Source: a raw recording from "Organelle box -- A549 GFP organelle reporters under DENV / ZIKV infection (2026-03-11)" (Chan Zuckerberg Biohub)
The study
Live A549 human lung adenocarcinoma cells, each well carrying one GFP-tagged organelle marker, were imaged in 3D every 6 h on a spinning-disk confocal. Conditions were two uninfected replicate wells, Dengue virus and Zika virus.

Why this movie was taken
It is one of 17 uninfected control fields (wells A5, B5) for the EDC4 marker, for comparison with 9 Dengue and 9 Zika fields; this field is from well B5. The collection is a survey, and this field was not chosen for any event. Left: GFP-tagged EDC4, a P-body marker, as the archive's maximum projection, which may not span the cells' whole depth; gamma 0.7, fixed contrast, brightest parts can saturate. Right: label-free phase of the same field, one plane. Both are grey. Only 4 frames, at 0, 6, 12 and 18 h after the first frame; in infected wells filming began a few hours after virus was added. 0.353 µm per pixel. Cells can move, divide or detach unseen between frames. No bleaching, drift or focus correction was added. Nucleus and membrane predictions are not shown.

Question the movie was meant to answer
Without virus, how is the EDC4 signal distributed within and between cells, and do it, cell shape or cell number change over 18 h?

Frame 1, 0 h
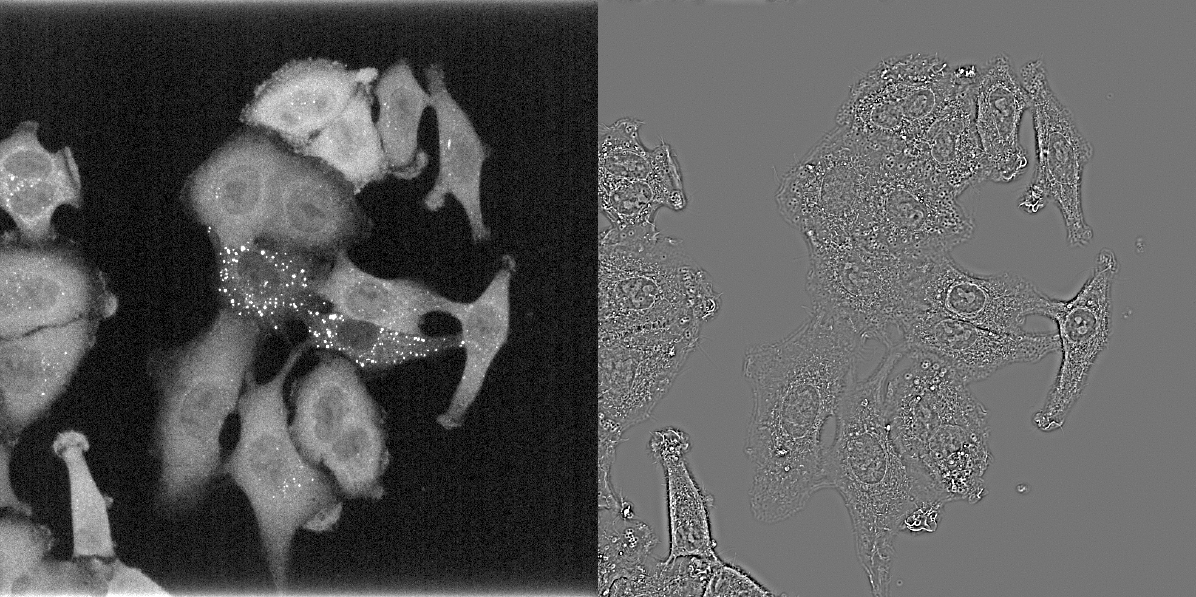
These A549 cells carry GFP on EDC4, a large scaffold protein that, from other work, links the decapping enzyme DCP2 to its activator DCP1a. With other decay factors and untranslated mRNAs it condenses into P-bodies, membraneless granules that exchange material with the cytosol. Flaviviruses are reported to disturb P-bodies, so this uninfected well shows how much granule number and cell behaviour vary without virus.

The population is already split. Two adjacent cells in the middle of the island hold dozens of bright cytoplasmic puncta each, around dark nuclei and in dim cytosol, as expected when much of the EDC4 sits in P-bodies; dozens is more than the 3–9 quoted for typical mammalian cells (PMC3534667). Most neighbours have a brighter, diffuse signal and few or faint puncta, though some hold small clusters, clearest between the two nuclei of a cell at the left edge and in a lower island cell. Diffuse brightness varies between cells. Their nuclei are also filled, with darker patches that are probably nucleoli. That is odd for so large a cytoplasmic protein, so some of this GFP may be a truncated or unfused product, although projected cytoplasm could add to it. The two punctate cells may be sisters or a differently tagged clone; a transient stress response in just those two is also possible.

In phase, the cells are spread and attached in loose islands, some elongated with narrow tails, and none is clearly rounded for mitosis.

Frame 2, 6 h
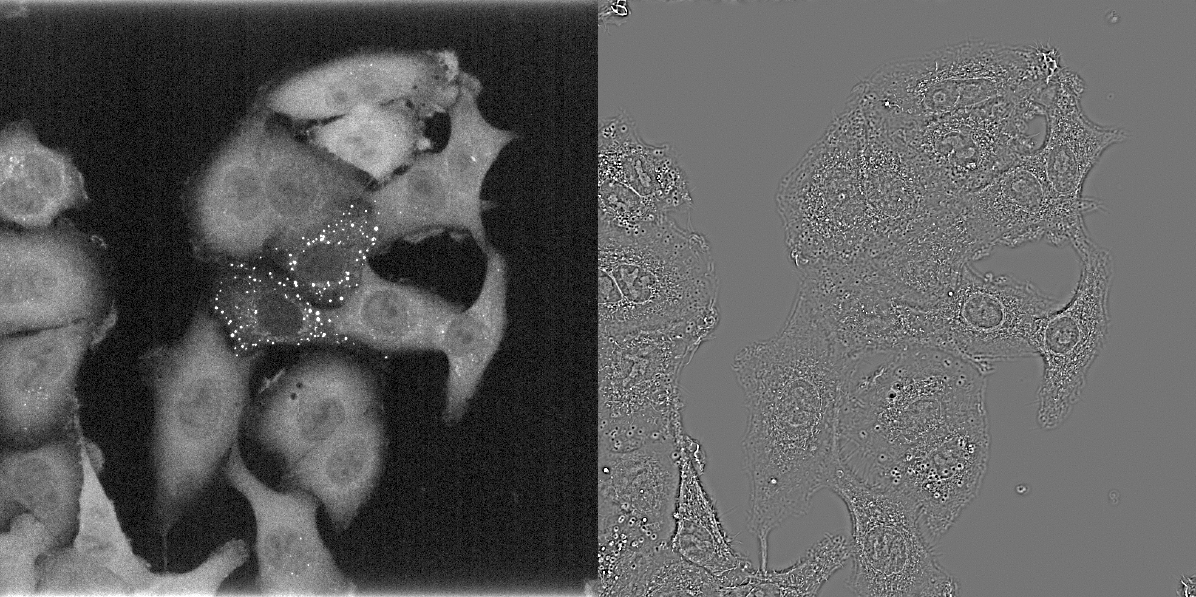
The strongly punctate state is holding: the same two-cell pattern remains six hours later, each cell with dozens of bright EDC4 puncta around a dark nucleus, and no neighbour has joined them. That weakens a brief stress response in these two and favours a stable difference, such as a separate tagged clone or a lasting difference in expression. Individual granules cannot be followed across this gap, so they may have dissolved, fused and re-formed while their overall abundance was maintained.

The diffuse cells have meanwhile lost many of their small granules. The clusters at the left edge and in the lower island cell have thinned, and the density of clear small puncta among diffuse cells has fallen by more than half. The bright puncta did not drop with them, so lost focus is unlikely to be the whole cause; relaxation after handling is possible, though cell flattening or bleaching of autofluorescent vesicles could contribute.

The cells themselves have moved. The lower punctate cell has probably retracted its long extension and become compact, while its partner shifted toward the open gap; which is which is not certain. At the island's edge, narrow cells have spread and joined their neighbours, probably through ordinary lamellipodial crawling and new contacts. A faint seam now runs between the two nuclei of the large diffuse body, suggesting two overlapping cells.

Diffuse cells keep their filled nuclei. No division is evident in the main island.

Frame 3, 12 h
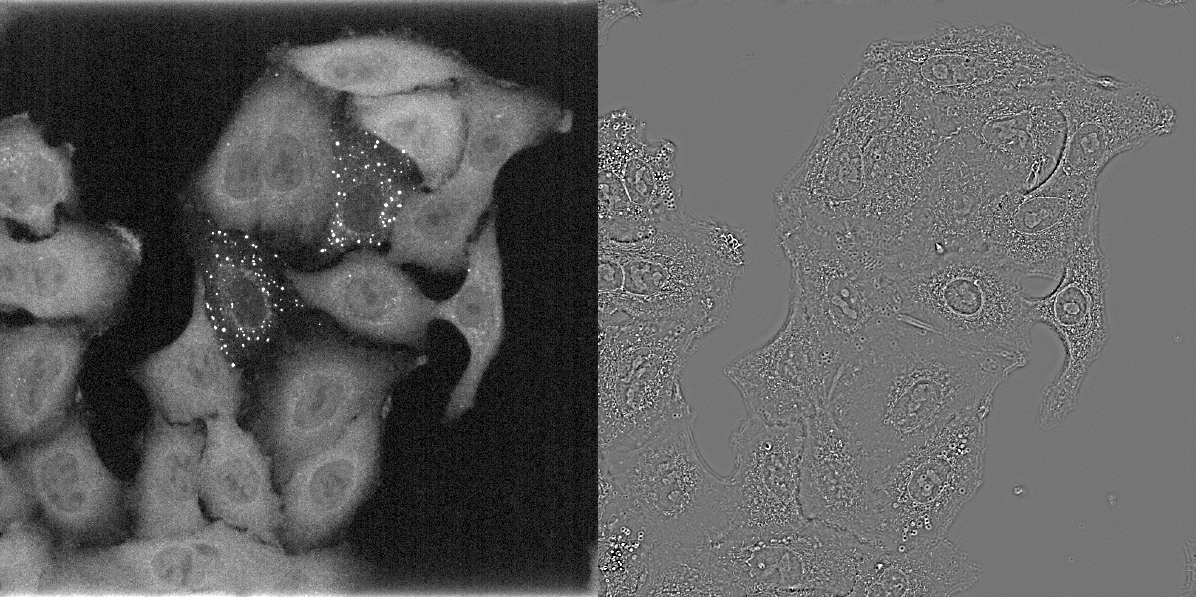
The strongly punctate state is staying with its two cells even as they move apart. Neighbours at 6 h, their nuclei are now several tens of micrometres apart: one cell has wedged between the large diffuse cell and the bright cell, and the other lies along the island's left edge. Each still holds dozens of EDC4 puncta, so the phenotype does not depend on their contact and is probably cell-intrinsic, consistent with a distinct tagged line or lasting expression difference. Diffuse neighbours touching them still show only small, faint granules, some around the nucleus.

The island has meanwhile rearranged like a loose epithelial sheet. Cells have spread into much of the internal gap, and phase shows thin cytoplasm between the separated punctate cells, where EDC4 signal is low. The lower diffuse pair has flattened and shows fewer vesicles, though focal depth may contribute.

Below the island's left edge, two similar cells now sit side by side. They may be daughters of an unseen division, but migration into the space is equally possible.

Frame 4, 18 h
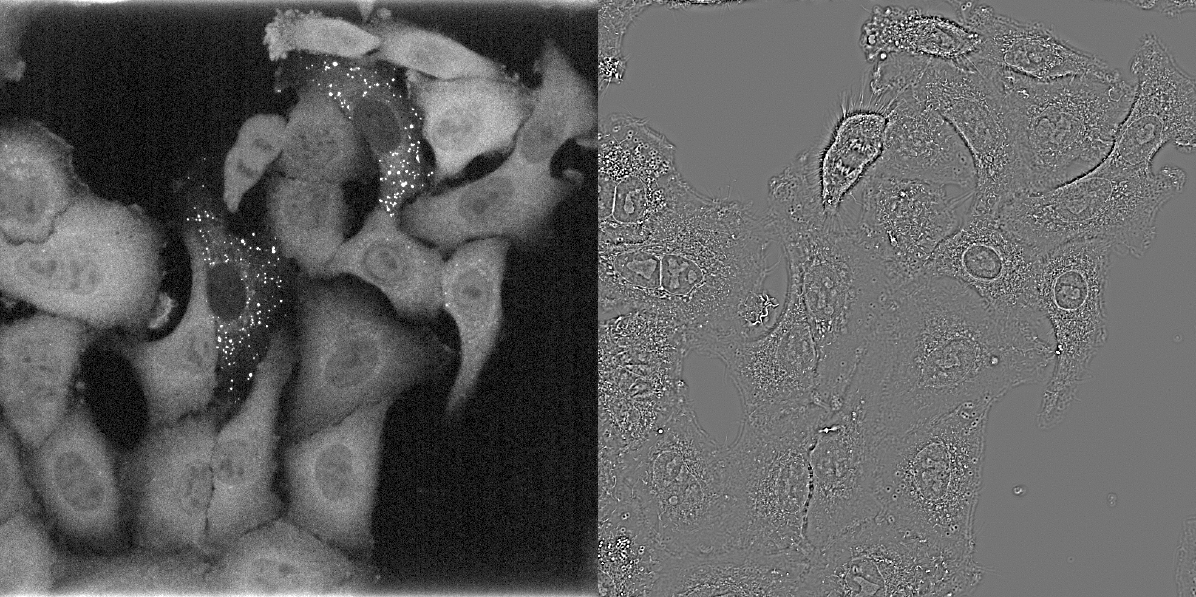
Cell division is now caught directly: a diffuse cell at the island's upper left edge is in anaphase. It has pulled in its edges, leaving a fringe of retraction fibres, and two parallel bars about 11 µm apart exclude EDC4 and match separated chromosome masses in phase; no furrow is clear yet. It shows no bright granules. In other human cells P-bodies disperse in mitosis (PMC3534667), but a diffuse cell has few to lose.

It lies where part of the large two-nucleus diffuse body sat at 12 h. Two smaller diffuse cells meeting at a border occupy the rest, and the three together have similar area and about 90% of that body's GFP signal. They are probably its descendants, one part having divided earlier, although separation of overlapping cells plus an arrival is possible. Along the top, the bright elongated cell has similarly become two cells with nearly equal shares of its signal, through division or separation.

The two strongly punctate cells have kept their state, each with dozens of EDC4 granules and a nucleus darker than its cytosol, while their bodies stretched. The upper one has moved toward the top of the island, and its granules lie mostly above and below the nucleus, with some along its side. A persistent, cell-intrinsic difference remains the best explanation; no diffuse neighbour has converted. Uninfected cells thus divide and change shape without a matching population-wide EDC4 shift in this interval.

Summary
EDC4 is a decapping scaffold that condenses with other decay factors and mRNAs into P-bodies, so its GFP signal is shared between granules and a diffuse pool. In these uninfected A549 cells that balance differs sharply between cells. At 0 h two adjacent cells hold dozens of bright puncta around dark nuclei, while their neighbours are mostly diffuse, with filled nuclei and few or faint puncta. The two cells remain neighbours at 6 h, separate by 12 h and stretch by 18 h, keeping dozens of granules throughout. No neighbour visibly converts. A lasting, cell-intrinsic difference is the likeliest explanation, although individual granules may have turned over between frames. The diffuse cells instead lose most of their small granules, chiefly by 12 h.

Around them, the island spreads into its gaps, extends new contacts and joins cells on its left side. At 18 h one diffuse cell at its upper edge is in anaphase, with two separated chromosome masses and a fringe of retraction fibres. More, smaller cells surround it, so division contributes to growth.

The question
Largely answered for this field. All four frames show EDC4 as strongly punctate in two cells and mainly diffuse, including over the nucleus, in most others. Diffuse brightness also varies between cells. This split persists for 18 h with no shift toward granules. Clear small puncta in diffuse areas fall from about 5 to 1 per 1000 µm², while bright puncta persist. Cell shape changes continually, and covered area grows from about 47% to 66% of the field. Nuclei in the main island rise roughly from 15 to 18; one division is directly seen, while other gains could be divisions or migration. Three other uninfected fields, from both wells, show similar spreading and small-puncta loss; two contain a few strongly punctate cells and one has none. Four frames and limited projection depth leave granule turnover and exact counts unresolved.

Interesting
1. The punctate cells have dark nuclei and dim cytosol, whereas diffuse cells have filled nuclei. Many diffuse cells may carry truncated or unfused GFP, so their signal may not report P-bodies. In another uninfected field two adjacent punctate cells become four by 6 h, suggesting an inherited state. Moderate confidence. Test by sorting and cloning both types, genotyping the tag, blotting for GFP, and co-staining EDC4 and DCP1a.

2. The large diffuse body with two nuclei at 0–12 h is replaced at 18 h by two smaller cells and an anaphase cell, together holding about 90% of its GFP signal. A seam at 6 h suggests it was two overlapping cells, which may have divided close together in time, as sisters can. The anaphase is secure; the lineage has low confidence. Test with 5–10 min imaging of labelled chromatin and membrane.

3. Small puncta in diffuse cells fade after 0 h, also in the other uninfected fields and a Dengue field, while strongly punctate cells keep theirs. This shared timing suggests recovery from handling rather than virus or focus; cell flattening or bleaching of autofluorescent vesicles remains possible. Moderate confidence in the loss, low in its cause. Test with full-depth stacks before and after transfer, plus endogenous DCP1a staining and untagged cells.

